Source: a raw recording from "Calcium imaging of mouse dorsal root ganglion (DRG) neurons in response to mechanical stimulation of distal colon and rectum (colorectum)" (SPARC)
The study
The authors keep DRGs connected to the colorectum ex vivo, stimulate the colorectum mechanically (distension, mucosal shear) and then chemically, and record which DRG neurons respond and where they lie.

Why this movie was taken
It is one of many recordings made to survey colorectal afferents across ganglia. It shows a T13 DRG from a male mouse (25.8 weeks, zymosan group; the record does not explain the group). VGLUT2 sensory neurons express GCaMP6f (brighter when calcium rises). The stimulus, read from the file name, is fluid flow along the colorectal lining; its onset is not recorded. Only a small share of a ganglion's neurons serve the colon. Top: widefield fluorescence, reduced in size. Bottom: the same field aligned, showing each spot's rise over its baseline relative to its surroundings (black none, white 4%), lightly smoothed in space and time. The bottom panel hides field-wide changes; movement, focus shifts or debris can light it up, and rings or crescents are probably dust. 175 frames, 0 to 34.8 s, one kept in 12, so brief events can be missed. The scale is not recorded, and the record's pixel size and frame rate do not fit this file.

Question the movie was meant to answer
Do any neurons in this ganglion change their calcium signal during mucosal shear, and if so, which and when?

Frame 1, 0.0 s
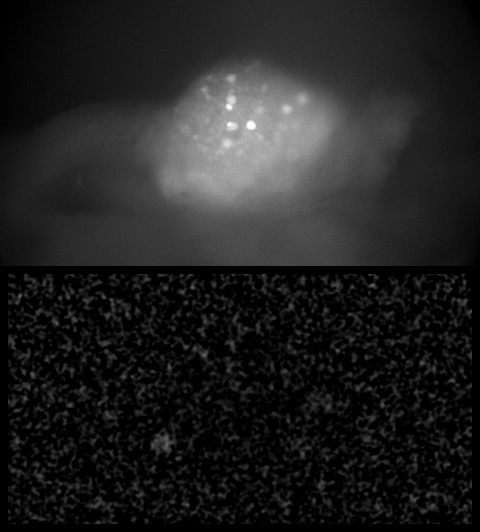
The T13 ganglion is a cluster of sensory cell bodies on a spinal nerve. Each neuron sends one axon branch to the periphery and another to the spinal cord, so a few of these somata should belong to axons ending in the colorectum. In work on other mechanosensory afferents, force at the ending opens mechanically gated cation channels. If the depolarisation reaches threshold, spikes travel along the axon and can invade the soma, where voltage-gated calcium channels open and GCaMP6f brightens. Flow along the mucosa tests whether any neurons here sense light shear; probably few will, since colonic afferents are sparse.

At the start, about a dozen VGLUT2-lineage somata stand out from a hazy glow, which probably comes from deeper, out-of-focus neurons and axons. The ganglion tapers on both sides into what are probably nerve and root. The brightest somata show no rise over baseline, so their brightness more likely reflects high GCaMP expression, steady high calcium or better focus than a response. Only a weak, diffuse patch at one lower margin of the ganglion, and a fainter one on the opposite flank, exceed the noise. Neither matches a sharp soma; each could be a deep neuron with raised calcium or slight tissue movement. Shear onset is unknown, so this cannot be called a resting state.

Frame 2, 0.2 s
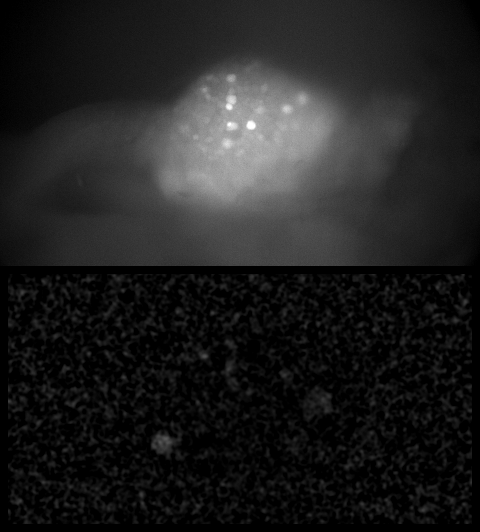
No neuron shows a convincing calcium response in this interval. The patch at the ganglion's lower margin stays in place at nearly the same strength. It stands out better mainly because the surrounding noise has dropped, and so does the fainter patch on the opposite flank. Their persistence argues against random noise. Each is two to three times as wide as a sharp soma, so a deep, blurred neuron with already raised calcium remains possible, as does displaced tissue at the edge.

Very faint rises now coincide with several sharply focused VGLUT2-lineage somata: a small one near the upper margin, the column of bright cells, and one toward the opposite flank. Colonic afferents are sparse, and these signals are weak, partly crescent-shaped and simultaneous, so a slight movement or focus change is more likely than shear-evoked firing. A spike-driven GCaMP6f transient should instead fill one soma, climb well above the noise and decay over roughly a second, which later frames can test.

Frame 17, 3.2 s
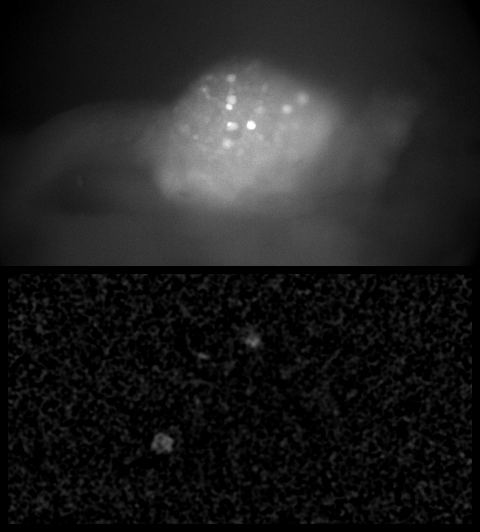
One neuron may be starting a calcium rise at the ganglion's upper margin. A compact patch absent at 2.2 s appears by 2.8 s and is slightly stronger at 3.2 s, while most of the ganglion stays quiet. A local onset within about half a second fits spikes invading a soma and opening its calcium channels. No bright, sharp soma lies there, so the source is probably a dim or slightly deep neuron. The signal is weak and close to the tissue edge, so movement is not excluded, and without a shear onset it could equally be spontaneous.

The lower-margin patch persists and is now slightly stronger and better outlined, which a single brief transient would not explain; sustained firing or a fixed artefact could. The opposite-flank patch has faded almost to noise, as calcium being cleared from a deep neuron would, though a focus drift could do the same. The faint rises over the bright column have also gone, while the small upper soma keeps only a thin streak, which still favours movement there.

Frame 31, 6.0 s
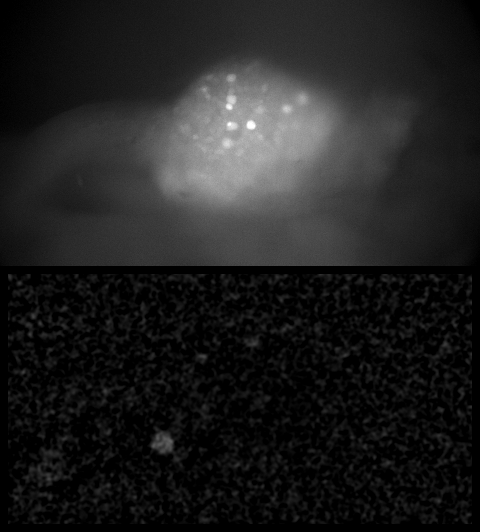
The possible neuron at the upper margin finishes its rise and starts a slow recovery. Its patch peaks near 3.8 s and still keeps about half its strength at 6.0 s, without spreading to neighbours. GCaMP6f in DRG somata can follow single spikes at up to 4 Hz [PMC6513768], so a half-fall taking about two seconds suggests firing that tapers off, or slow calcium clearance by pumps and mitochondria. The signal stays weak and could still be movement.

The whole ganglion lurches by a few hundredths of a soma's width between about 4.6 and 5.4 s. Other shear and distension recordings in the dataset show a similar disturbance near 5 s, so this is probably the stimulus starting. If so, the upper-margin rise came first and was not evoked by flow, and no soma brightens with the jolt.

The lower-margin patch holds its place, width and strength through the jolt. Tonic firing in a deep, blurred neuron could sustain it, as could a fixed optical artefact. A faint haze appears at about 5.6 s outside the ganglion, where no somata are visible, so it is probably tissue or fluid set moving.

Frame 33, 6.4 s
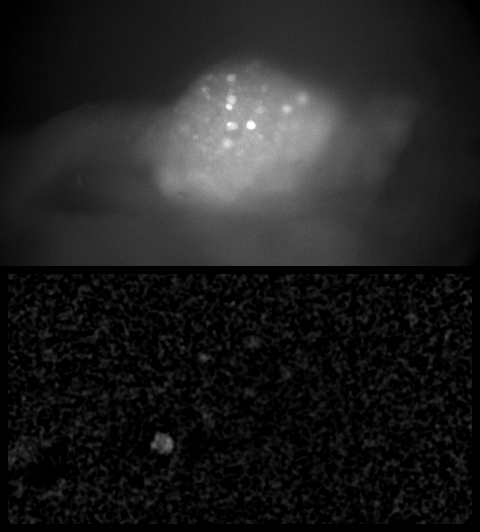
No neuron starts a new calcium rise in these 0.4 s. The possible upper-margin neuron keeps about half its peak signal through 6.4 s. Slow calcium clearance or low-rate firing could leave such a tail, but so could a small focus shift. The small upper soma also keeps its weak spot, now rounder than a streak, though the change is no larger than its earlier flicker.

The lower-margin patch stays fixed and about as strong, with a slightly crisper edge. Sustained calcium in a deep neuron and a fixed artefact both remain possible.

The haze beyond the ganglion vanishes at 6.2 s and reappears farther out at 6.4 s, leaving a dark area where it was. Somata cannot relocate like this, which supports drifting material or moving tissue or fluid. It follows the ganglion's jolt by about a second, so the two may share a cause, but the haze alone does not show what the colorectum is receiving.

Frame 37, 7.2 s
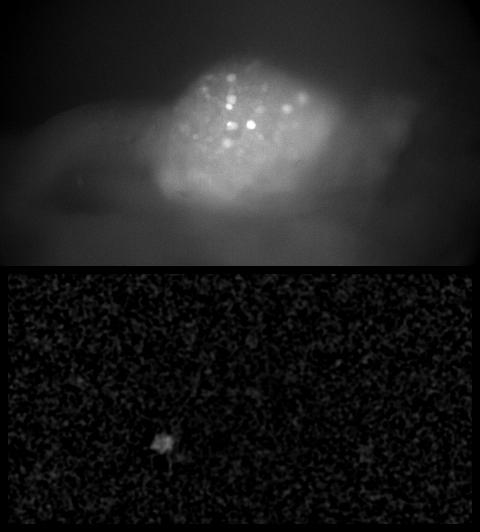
No neuron starts a clear calcium rise in this interval. The possible neuron at the upper margin keeps losing calcium signal, down to about a third of its peak by 7.2 s but not yet lost. Such a gradual decline fits firing that has nearly stopped while pumps clear what remains, though a small focus change could contribute to so faint a signal. The small upper soma nearly loses its spot by 7.0 s, consistent with flicker and not a sustained response.

The lower-margin patch keeps its place and is, if anything, at its strongest near 7.2 s. From 7.0 s a thin streak descends from its side along the dark area beneath it. It could be taken for an axon filling with calcium, but a line bordering a dark area at the ganglion's edge more likely marks slightly shifting tissue.

From about 6.6 s the ganglion trembles by roughly a fiftieth of a soma's width from frame to frame. Another shear recording of this ganglion trembles in the same way and its distension recordings do not, so the tremor probably comes from fluid running through the colorectum. If so, flow has been on for a second or more without a sharp soma responding.

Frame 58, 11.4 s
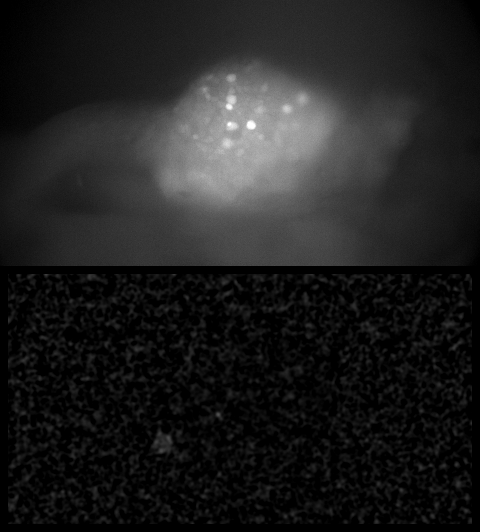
A small neuron in the lower part of the soma cluster probably fires in repeated bursts. Its compact spot, over a dim, sharply focused soma, starts near 8.0 s, peaks at 8.6 s, falls to about a third by 9.6 s, rises again to a smaller peak at 10.4 s, and is climbing a third time by 11.4 s. Each fast rise fits a spike burst opening somatic calcium channels, and each fall fits calcium clearance; the smaller second peak suggests fewer spikes. The small upper soma flickers at 8.6 s too, so a shared movement is possible, but the brighter somata stay dark and the spot keeps its position, which argues against it.

The tremor that probably marks flow continues steadily. The first burst comes about three seconds after the ganglion's jolt. In other work, mucosal afferents are silent at rest and answer light stroking with a brief burst [PMC6288476]. Delayed, repeated bursts could reflect fluctuating flow or spontaneous firing, so a link to shear is possible but unproven.

The lower-margin patch weakens gradually from its maximum near 7.2 s to just over half by 11.4 s, without moving. Slowly falling calcium in a deep neuron would do this, but so would tissue or focus drift. The streak beside it is gone by 8.0 s, further weakening the axon reading.

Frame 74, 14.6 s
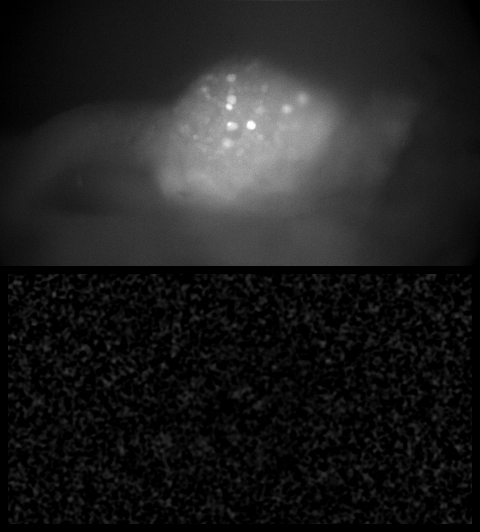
The small neuron in the lower soma cluster completes a third burst. Its spot peaks again at 11.6 s, at about two thirds of the first peak, and falls by more than half within a second, leaving a faint trace after 12.6 s. Three bursts spaced 1.2 to 1.8 s apart, in a spot that does not move, fit one neuron firing intermittently better than a passing tissue shift. The tremor attributed to flow stays constant while the bursts come and go, so any link would need the drive at the ending to vary.

The lower-margin patch keeps fading in place. It recovers partly near 13.0 s, then falls to about a third of its maximum by 14.6 s. This uneven decline argues against an artefact fixed in the optics. A deep neuron whose firing wanes, or which clears a large calcium load slowly, would dim like this. Slow focus or tissue drift remains possible, and faint, broad smudges elsewhere at 14.6 s leave room for it.

The brightest somata stay dark, and no other neuron starts a clear response.

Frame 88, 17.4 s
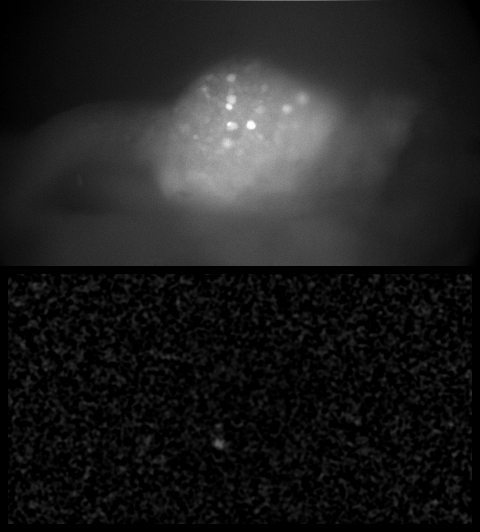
A neuron in the hazy lower half of the ganglion, below the cluster of sharp somata, begins a calcium rise at the end of this interval. Its spot is faint at 17.0 s and clear by 17.4 s, slightly wider than one sharp soma, though still weaker than the small cluster neuron's first burst. Such an abrupt local onset fits spikes invading a slightly deep soma and opening its calcium channels. A smaller, fainter spot just above it, appearing at 17.0 s, could be a second neuron or part of the same cell's axon. It lies below the small neuron that burst earlier and is a different source.

The tremor attributed to flow does not change at this onset, which argues against movement, and the brightest somata stay dark. If flow began near 5 s, this neuron took about twelve seconds to respond, long for direct activation by light shear; slow build-up at the ending, irritation or spontaneous firing are alternatives.

The lower-margin patch completes its decline, from a weak trace at 15.2 s to noise by about 17 s. The whole fade took nearly ten seconds, compatible with slow calcium loss from a deep neuron as well as with focus drift.

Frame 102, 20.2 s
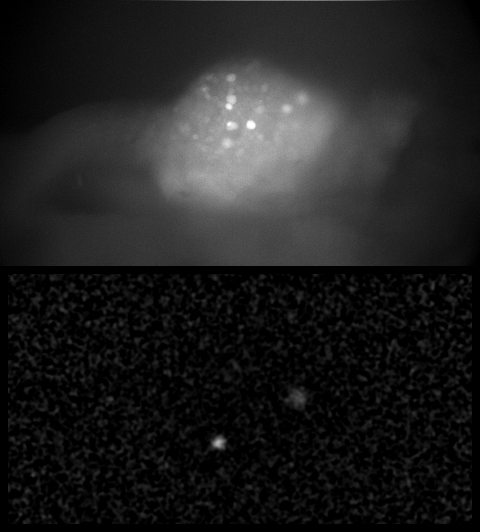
The neuron in the hazy lower half of the ganglion is now the strongest candidate for a sustained calcium response. Its signal climbs from 17.4 s to about 18.6 s, then holds nearly steady in place through 20.2 s. Such a ramp and plateau fits repeated spikes, with calcium entry coming to balance its removal. Above about 8 Hz GCaMP6f in these somata no longer separates spikes and only its raised level reports firing [PMC6513768]. The sharp somata stay dark, so movement is a weaker explanation than before. The small spot above it fades by 18.4 s.

A second source, probably a neuron, activates on the opposite flank, below the sharp somata there. Its patch is barely visible at 19.2 s, clear by 19.8 s and persists at 20.2 s. It is wider and weaker, as expected of a deeper soma whose signal is scattered and diluted by background glow.

The tremor attributed to flow is already many seconds old and unchanged, so different shear thresholds do not readily explain two onsets two seconds apart. Fluctuating flow, slow recruitment of endings or independent spontaneous firing remain possible.

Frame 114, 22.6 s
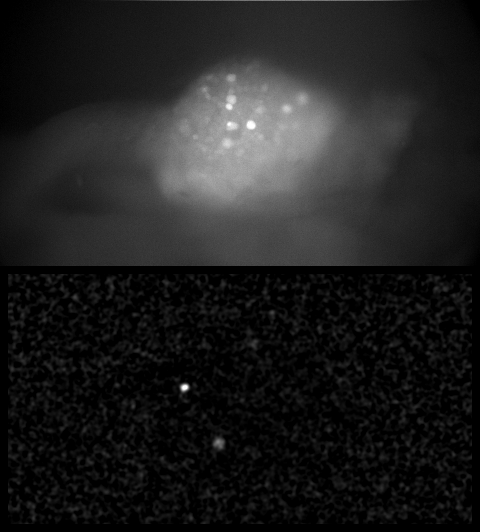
A third neuron, at the flank of the sharp soma cluster, begins firing and gives the strongest signal so far. Its compact spot, at or beside a dim soma, is only just emerging at 21.0 s, bright at 21.4 s, about half as strong at 21.8 s, then climbs again to a higher peak at 22.6 s. This rise, partial decay and larger second rise fits two spike bursts, with calcium from the second adding to what the first left uncleared. Movement is unlikely because the much brighter somata stay dark, and the spot's small, crisp outline suggests a shallow cell.

The hazy lower-half neuron loses about a third of its signal by 21.4 s, then partly recovers by 22.2 s without moving. A fall with a rebound fits a firing rate that wanes and picks up again, more than simple clearance. The opposite-flank source fades towards noise by about 22.6 s, completing a transient of three to four seconds. The upper-margin source, quiet since about 8 s, weakly brightens again from 22.0 s, at less than half its earlier strength.

Several sources changing within five seconds could share a drive, but the tremor attributed to flow does not change with them, so independent spontaneous firing remains possible.

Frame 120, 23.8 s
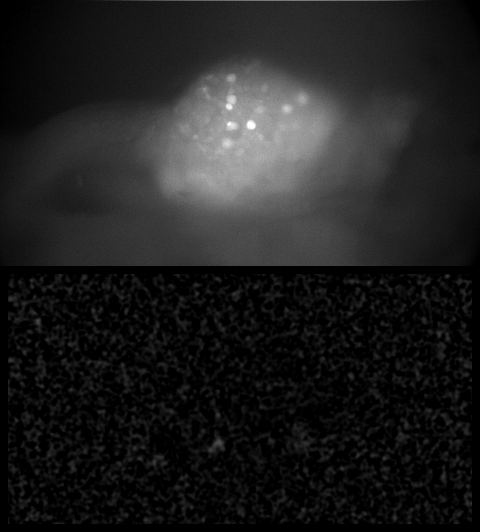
The third neuron, at the flank of the sharp soma cluster, stops firing and clears its calcium. Its spot stays bright to 22.8 s, drops sharply by 23.0 s, is only a weak dot at 23.4 s and nearly lost in noise by 23.8 s. A fall to less than half within about 0.4 s, without any shift in position, is the speed expected of GCaMP6f once spikes cease and pumps remove the calcium. It strengthens the reading of brief bursts, although the peak size is unknown because the display saturates at 4%.

The hazy lower-half neuron loses signal more slowly, about 40% over the same interval, more than six seconds after onset. Continued firing at a falling rate fits, as could slower clearance from a more heavily loaded soma. By 23.8 s its round outline has turned ragged, so slight focus drift may contribute.

The upper-margin source also fades back by 23.8 s, ending a second, weaker event. A faint, broad patch builds on the opposite lower flank from 23.2 s, and the small lower-cluster neuron gives at most a weak flicker at 23.8 s. No other neuron starts a clear response.

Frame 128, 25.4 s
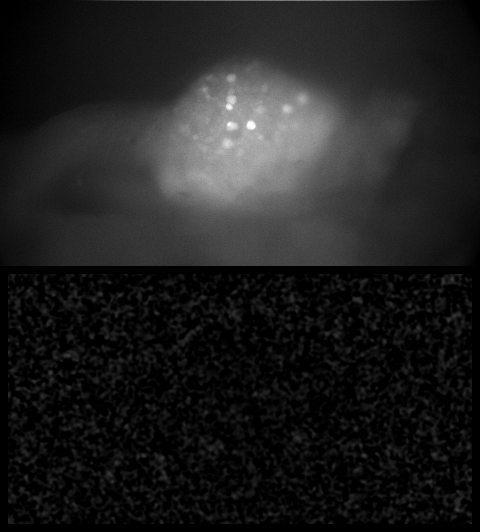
The neuron in the hazy lower half of the ganglion winds down its first long response. Its signal is still distinct at 24.0 s, weak at 24.4 s and near noise by 24.6 s, but a residue of under a fifth of its peak remains through 25.4 s. The loss runs smoothly on from the decline that began near 22.2 s, with a half-time of nearly two seconds. That is far slower than the third neuron's fall, so firing probably waned instead of stopping abruptly; slow clearance from a heavily loaded soma could look the same. Its ragged outline leaves room for focus drift.

The patch on the opposite lower flank stays in place through 25.0 s, then fades by 25.4 s. A weaker patch lay at this site near 0.8 s, so a fixed deep source that brightens now and then, perhaps a neuron, is more likely than random noise, though tissue movement at the edge remains possible.

No sharp soma responds. The ganglion is nearly quiet again, yet the tremor attributed to flow continues, so this lull is probably not the stimulus ending.

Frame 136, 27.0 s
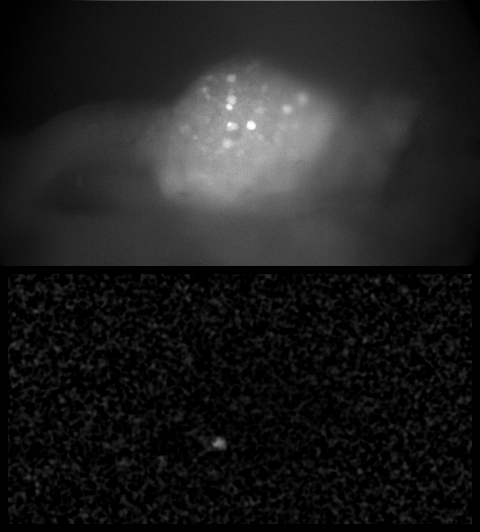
The neuron in the hazy lower half of the ganglion starts firing again, about a second after its first response faded to a residue. Its spot begins to grow at about 25.6 s, is faint and broad at 26.0 s, then climbs to a compact, soma-sized signal by 26.8 s that holds at 27.0 s. Such a ramp fits repeated spikes bringing calcium in faster than pumps remove it, and shows the cell had not simply adapted to silence.

The small neuron in the lower soma cluster fires too. Its spot returns at 26.0 to 26.2 s, at just over half of its first peak, and is gone by 26.8 s. It lies exactly where the bursts near 8.6, 10.4 and 11.6 s did, so the same cell has been active again after a long pause. The bright somata stay dark, which argues against movement.

The two cells rise within half a second of each other, which could reflect shared drive, but the small cell's earlier bursts had no such partner, so coincidence is likely enough. Fluctuating flow or spontaneous bursting could drive them. Colonic contraction is less likely if the bath contained nifedipine, as in this preparation's lumbosacral version [PMC6513768].

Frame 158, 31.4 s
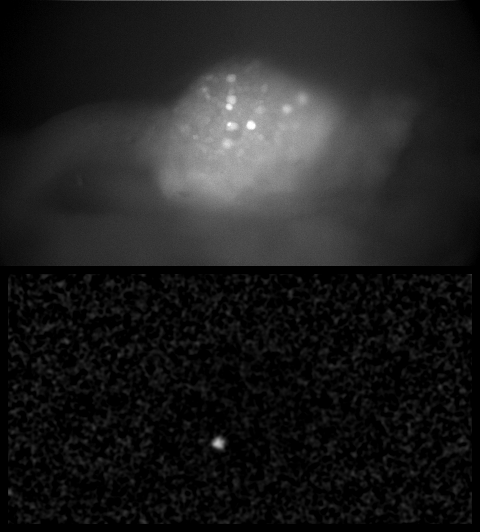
The neuron in the hazy lower half of the ganglion not only keeps firing, it probably fires harder. Its second response stays near one level from 27.0 to 29.0 s, with small dips, then climbs by about half to a stronger, compact, soma-sized signal by 29.6 s that is sustained through 31.4 s. A rise lasting over five seconds needs continuing calcium entry, most simply from repeated spikes at an increasing rate. Calcium release from internal stores could add to it.

The tremor attributed to flow stops at about 27.8 s, as it does in another shear recording of this ganglion, so flow probably ended here. The neuron strengthens after that, and nothing falls silent when the tremor ends. A cell driven by ongoing shear should weaken, so this favours firing that is not tied to flow: intrinsic bursting, a delayed after-response, or sensitisation. Its slight excess over the first response is too small to settle among these.

A slow focus shift could exaggerate the growth, since the somata have softened a little, but the bright somata stay dark and the spot does not move. No other neuron responds clearly.

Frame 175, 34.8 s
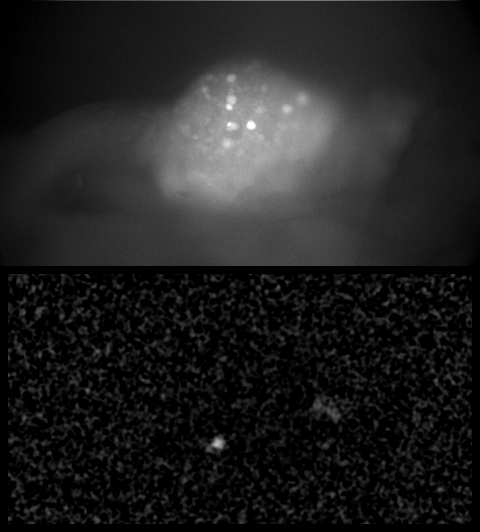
The neuron in the hazy lower half of the ganglion is still active when the recording ends, nine seconds into its second response and about seven seconds after the tremor attributed to flow stopped. Its signal dips slightly near 32.8 s and returns, otherwise holding steady, so calcium entry from repeated spikes probably balances removal. Firing that outlasts the probable stimulus by this long suggests spontaneous or after-discharge activity. Its slightly ragged side at 34.8 s coincides with higher noise across the field, so it need not be a neighbour joining in.

Farther out on the opposite flank, a wide, weak patch appears between 33.6 and 34.2 s and persists at 34.8 s. It is centred about three soma widths from the source that brightened near 20 s, so it is probably a different one. It could be a deep neuron, but the ganglion's edge is close and movement could produce it.

The lower-half neuron's two long responses, the flank cell's double burst and the small cluster neuron's repeated bursts are the best evidence of neuronal activity. None is locked to the probable start or end of flow, so none can be called shear-evoked.

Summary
The T13 ganglion holds sensory somata whose axons reach peripheral tissue and spinal cord; tracing places some colorectal afferents at T13 to L1 [PMC6513768]. In other mechanosensory afferents, force at the ending opens cation channels, and the resulting spikes can invade the soma and admit calcium, which GCaMP6f reports. The bright, sharp VGLUT2-lineage somata showed no clear response at any time.

The ganglion jolts slightly near 5 s and trembles until about 27.8 s. Another shear recording of this ganglion does the same, while its distension recordings shift in held steps instead, so flow probably ran from about 5 to 28 s.

A small neuron in the lower soma cluster burst near 8.6, 10.4 and 11.6 s and again near 26 s. A neuron in the hazy lower half fired from 17.0 s, waned to a residue by 24.6 s, restarted near 25.6 s, strengthened after 29 s and was still active at 34.8 s. A neuron at the flank of the sharp cluster gave a double burst from 21.0 s, cleared by about 23.8 s. Weaker, wider sources brightened at the upper margin (peaks near 3.8 and 22.6 s) and on the opposite flank (19 to 23 s). A wide patch at the lower margin was present from the start, was strongest near 7 s and faded over nearly ten seconds.

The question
The movie answers this partly. Three neurons probably change their calcium: the hazy lower-half cell (onset 17.4 s, waning at 23.8 s, strong again at 34.8 s), the cell at the flank of the sharp cluster (21.4 to 23.4 s), and the small lower-cluster cell (8.6, 10.4, 11.6 and 26.0 s). Their compact signals keep their positions while the bright somata stay dark and the tremor stays constant, which argues against movement. The upper-margin, opposite-flank and lower-margin patches are weaker candidates.

Whether shear caused any of this is not shown. If the tremor marks flow, no neuron responds at its onset; the first compact response follows by about three seconds and the others by twelve or more. The upper-margin and lower-margin signals precede it, and the lower-half neuron strengthens after it ends. Mucosal afferents are usually silent at rest and answer light stroking with a brief burst [PMC6288476], which these patterns do not clearly match. Other recordings of this ganglion also contain cells with raised calcium from their first frame, so ongoing activity is a real alternative. Nothing shows that these neurons innervate the colorectum.

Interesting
1. The lower-half neuron's second response grew after the tremor stopped and slightly exceeded its first. This could mean intrinsic bursting, after-discharge or sensitisation. I am fairly sure of the two episodes, unsure of the cause, and the end of flow is inferred from tissue motion. Recording flow and pressure alongside imaging, with a long no-flow period and a block of axonal conduction, would separate these.

2. The small lower-cluster neuron fired three bursts 1.2 to 1.8 s apart, then paused for about fourteen seconds before another near 26 s, when the lower-half neuron restarted. Shared drive or coincidence could explain the pairing; its earlier bursts had no such partner. Confidence in the bursts is fair, in the pairing low. Imaging at full frame rate over several shear trials would test whether the timing repeats.

3. Wide patches come and go at several places on the opposite flank: one at 0.0 s, another about three soma widths away near 20 s, and one at 34.8 s little more than a soma width from the first. A patch lower on this flank appeared at the same site near 0.8 and 24 s. The same flank also brightens in a distension recording of this ganglion. Deep neurons with ongoing activity and edge movement are both plausible. Two-photon imaging with a calcium-insensitive reference fluorophore would help.

